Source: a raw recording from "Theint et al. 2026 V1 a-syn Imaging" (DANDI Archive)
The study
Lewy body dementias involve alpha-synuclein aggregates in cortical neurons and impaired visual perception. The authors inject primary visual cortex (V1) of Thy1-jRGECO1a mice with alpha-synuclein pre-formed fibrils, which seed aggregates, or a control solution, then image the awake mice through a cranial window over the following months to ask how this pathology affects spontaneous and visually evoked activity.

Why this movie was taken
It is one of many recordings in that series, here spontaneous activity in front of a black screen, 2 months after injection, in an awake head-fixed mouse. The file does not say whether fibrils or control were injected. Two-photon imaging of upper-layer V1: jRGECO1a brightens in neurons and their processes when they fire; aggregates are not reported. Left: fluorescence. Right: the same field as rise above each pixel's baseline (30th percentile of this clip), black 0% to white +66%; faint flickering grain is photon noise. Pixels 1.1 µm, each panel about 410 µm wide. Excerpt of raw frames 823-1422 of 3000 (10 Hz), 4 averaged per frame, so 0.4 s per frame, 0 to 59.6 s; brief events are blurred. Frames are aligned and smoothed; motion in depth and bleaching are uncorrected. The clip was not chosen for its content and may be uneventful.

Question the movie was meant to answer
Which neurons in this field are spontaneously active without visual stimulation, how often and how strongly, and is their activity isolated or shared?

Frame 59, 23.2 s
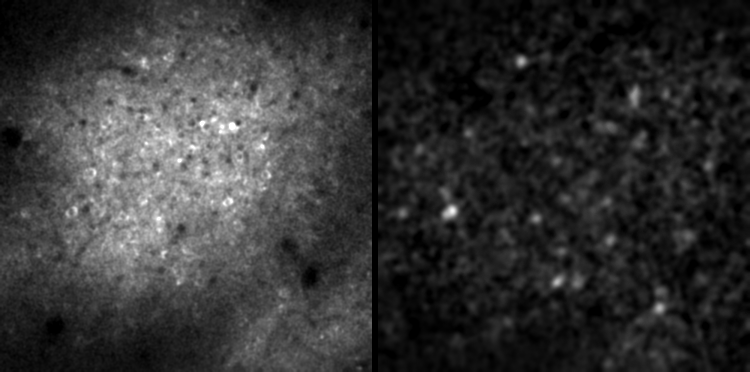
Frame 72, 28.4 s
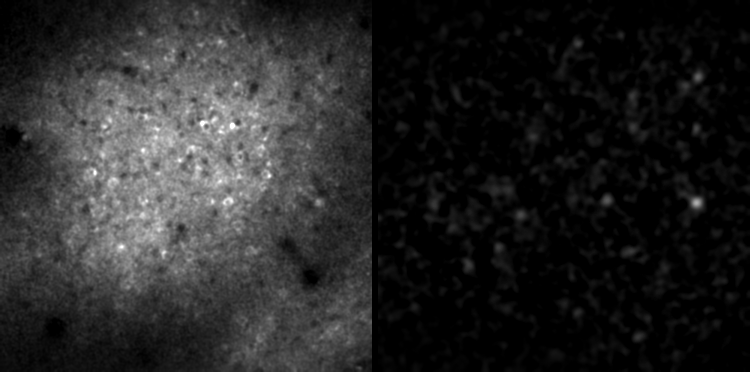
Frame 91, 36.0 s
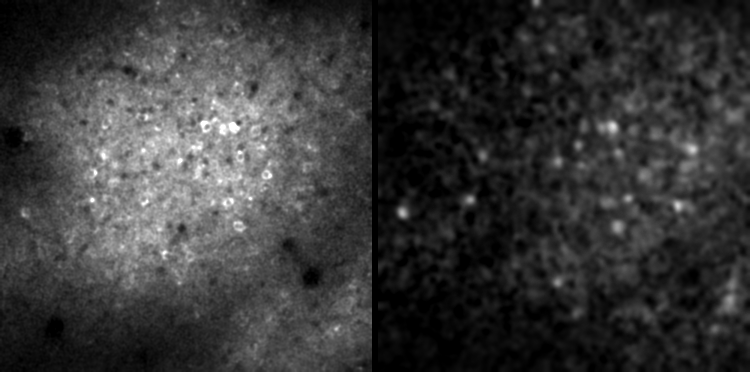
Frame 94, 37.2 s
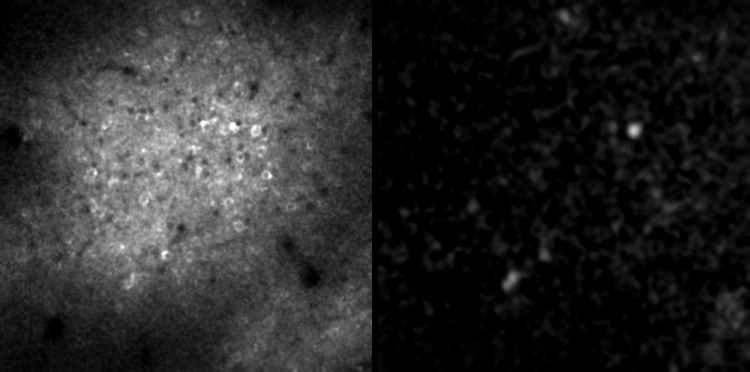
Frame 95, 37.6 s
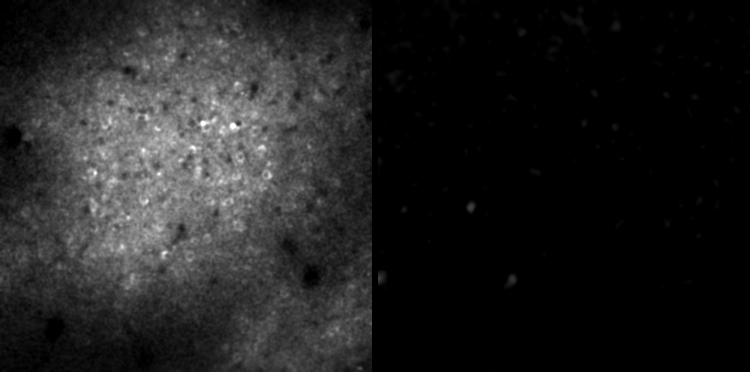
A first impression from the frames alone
Field-wide drops seem to come just before broad rises, like a down-then-up transition. Seen: the field drops below its quiet level at 37.6 s (frame 95), then jumps to the strongest shared rise of the clip at 38.0-38.8 s. The notes give weaker drop-rise pairs at 22.4/23.2 s and 41.2/42.0 s, and several cells rise 0.4-0.8 s after the 1.6 s drop. Established: cortical populations can pause together and then rebound. Inference: the drops could be brief silences of shared input that set up the next wave, so drops and rises would be one process. Against this: the baseline is already a low percentile, so a further near-uniform drop also fits a brightness change, and the drops at about 7.2 and 44.4 s have no equally clear rebound.

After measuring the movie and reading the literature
Brief shared silences in V1, rebound unproven
In six one-minute recordings from three mice, the imaged patch of visual cortex dims briefly when its neurons fire less together (76 of 80 dips), but a clear rise in brightness follows only 21 of the 80.

The decisive check, every dip across 3000 raw frames with laser, running and pupil records, could not be run. What follows rests on 150 averaged frames in each of six movies from three mice.

The reader saw the V1 field sink just before broad rises. The events exist: at 37.6 s brightness is 8.4% below the median and over the next three frames 9-11% above; 22.4/23.2 s and 41.2/42.0 s are weaker.

The dips go with quieter cells. Somatic transients, measured against each soma's surround, have fewer onsets than the movie mean at 76 of 80 dips, 15 of 16 in this clip. Pooled, onsets fall to 0.36 of average, below all 3000 time shifts, and remain low when dips are defined away from cells. Uniform dimming cannot do this: scaling frames by 0.91 left the count unchanged. The frame 95 dip is also graded across the field. Vessel lumens follow neuropil both down and up, so they do not decide. Motion in depth is less certain: onsets stay low at the 57 dips with good template match, but that measure itself varies with activity.

The rebound is weaker. A rise above one SD follows 5 of 16 dips here, as in surrogates (31% and 32%), and 21 of 80 overall. Post-dip onsets equal the movie average (1.01, p=0.45), above the mean after 35 of 80 dips. Three results go the other way. The large pair is uncommon in surrogates (3.8%), though chosen by eye. Onsets are higher after than before dips by 0.14 of average (p=0.025-0.033). And a null keeping brightness and firing coupled expects only 0.93 after dips (p=0.015; local excess p=0.006). That null does not reproduce skewed counts, and its effect is absent in the main clip (p=0.40) and nominal in two of six movies. Several windows and surrogates were tried without correction. A strong, regular rebound is unlikely; a small one is open.

Averaging over 0.4 s may hide faster silences and blur dip order; a single disturbed raw frame would be invisible. Cause is untested: calling these electrical down states is inference, and neither movement nor fibrils can be assessed.

Up/down alternation in quiet wakefulness is established (PMC5444901), as is neuropil as a population signal (PMC9950142; PMC5519560). The source paper could not be opened. What remains is a count of somatic quieting at neuropil dips in this dataset, of modest interest.

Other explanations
1. Laser or detector change. Supporting: mostly one sign; lumens fall equally. Against: onsets drop although planted scaling changes none; frame 95 is graded. About 4% as main cause.
2. Motion in depth. Supporting: uncorrected, no independent marker. Against: onsets remain low at the 57 of 80 drops whose template match is at or above the median, in all six movies; shifts at frames 94-96 <=0.4 px. This test is weak, because template match falls when cells are active (r -0.36 to -0.57), so quiet frames match better anyway; 2 of 16 main-clip drops are in the worst tenth. About 10%.
3. Down-then-up rebound as one process. Supporting: frames 95-98; main-clip onsets 1.45 of average 0.8 s after drops; stricter null p=0.006-0.015. Against: 59 of 80 drops have no rise above 1 SD; only 35 of 80 have above-mean onsets in the next 1.2 s; main-clip trace test p=0.55-0.73. About 25%, small effect; about 5% for a strong one.
4. Movement or arousal onset after a quiet spell. No behaviour record; untestable.
5. Fibril effect. Injection identity not given; untestable.

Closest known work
Nearest: PMC5444901 (opened, passages). Awake head-fixed mice in quiet wakefulness show frequent up/down transitions in patch recordings. Same: alternating shared lows and highs when awake. Differs: membrane potential, interneuron manipulation, no field calcium dips. Left as new here: only a count of somatic onsets at and after neuropil dips in this dataset.
PMC9950142 (opened, passages): Thy1-GCaMP6f neuropil correlates with LFP and is tested for detecting up/down states. Same: neuropil as state proxy. Differs: anaesthetised S1; awake left for future work.
PMC5519560 (opened, passages): V1 layer 2/3 neuropil fluctuations coherent over 200 µm, also in quiet wakefulness; lumen-to-neuropil ratio 0.6. Same: shared fluctuation. Differs: visual-stimulation noise correlations.
PMC8643497 (opened, passages): striatal fibril seeding, awake S1; higher pairwise correlation with whisking, none different at rest. Differs: area, route, no shared lows analysed.
PMC8632658 (opened, passages): awake two-photon plus LFP; a few cells decrease after vibrissa stimulation. Different event.
PMC12632314 (not opened, search entry): induced ON/OFF periods in awake mice.

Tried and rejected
Lumen versus ring: uninformative. Structural contrast slope as a laser test: main 0.74±0.05 over all frames but 0.64±0.18 on dips alone, and 0.93±0.19 in rec_16236138; does not decide. Template match as focus test: confounded by activity. Depth against rise: r -0.49 to +0.42. Trace-based rebound: first surrogate pooled p=0.014 for peak after drops and 0.023 for the difference; over three surrogate types, three windows and three measures p is 0.012-0.76, so many tests were tried and none is corrected for that. Onset-based rebound: time-shift null p=0.45, coupled null p=0.015. Detector checks: planted 2 SD rises found in all six movies; planted +15% onsets p=0.02 against time shifts and below 0.001 against the coupled null.

Averaging and excerpting: 0.4 s averages can merge or hide faster silences and blur the order of dip and rise; 60 s excerpts give few dips. The percentile baseline affects only the right panel; I measured the left. Averaging cannot by itself remove somatic onsets at dips, but one disturbed raw frame per average cannot be seen.

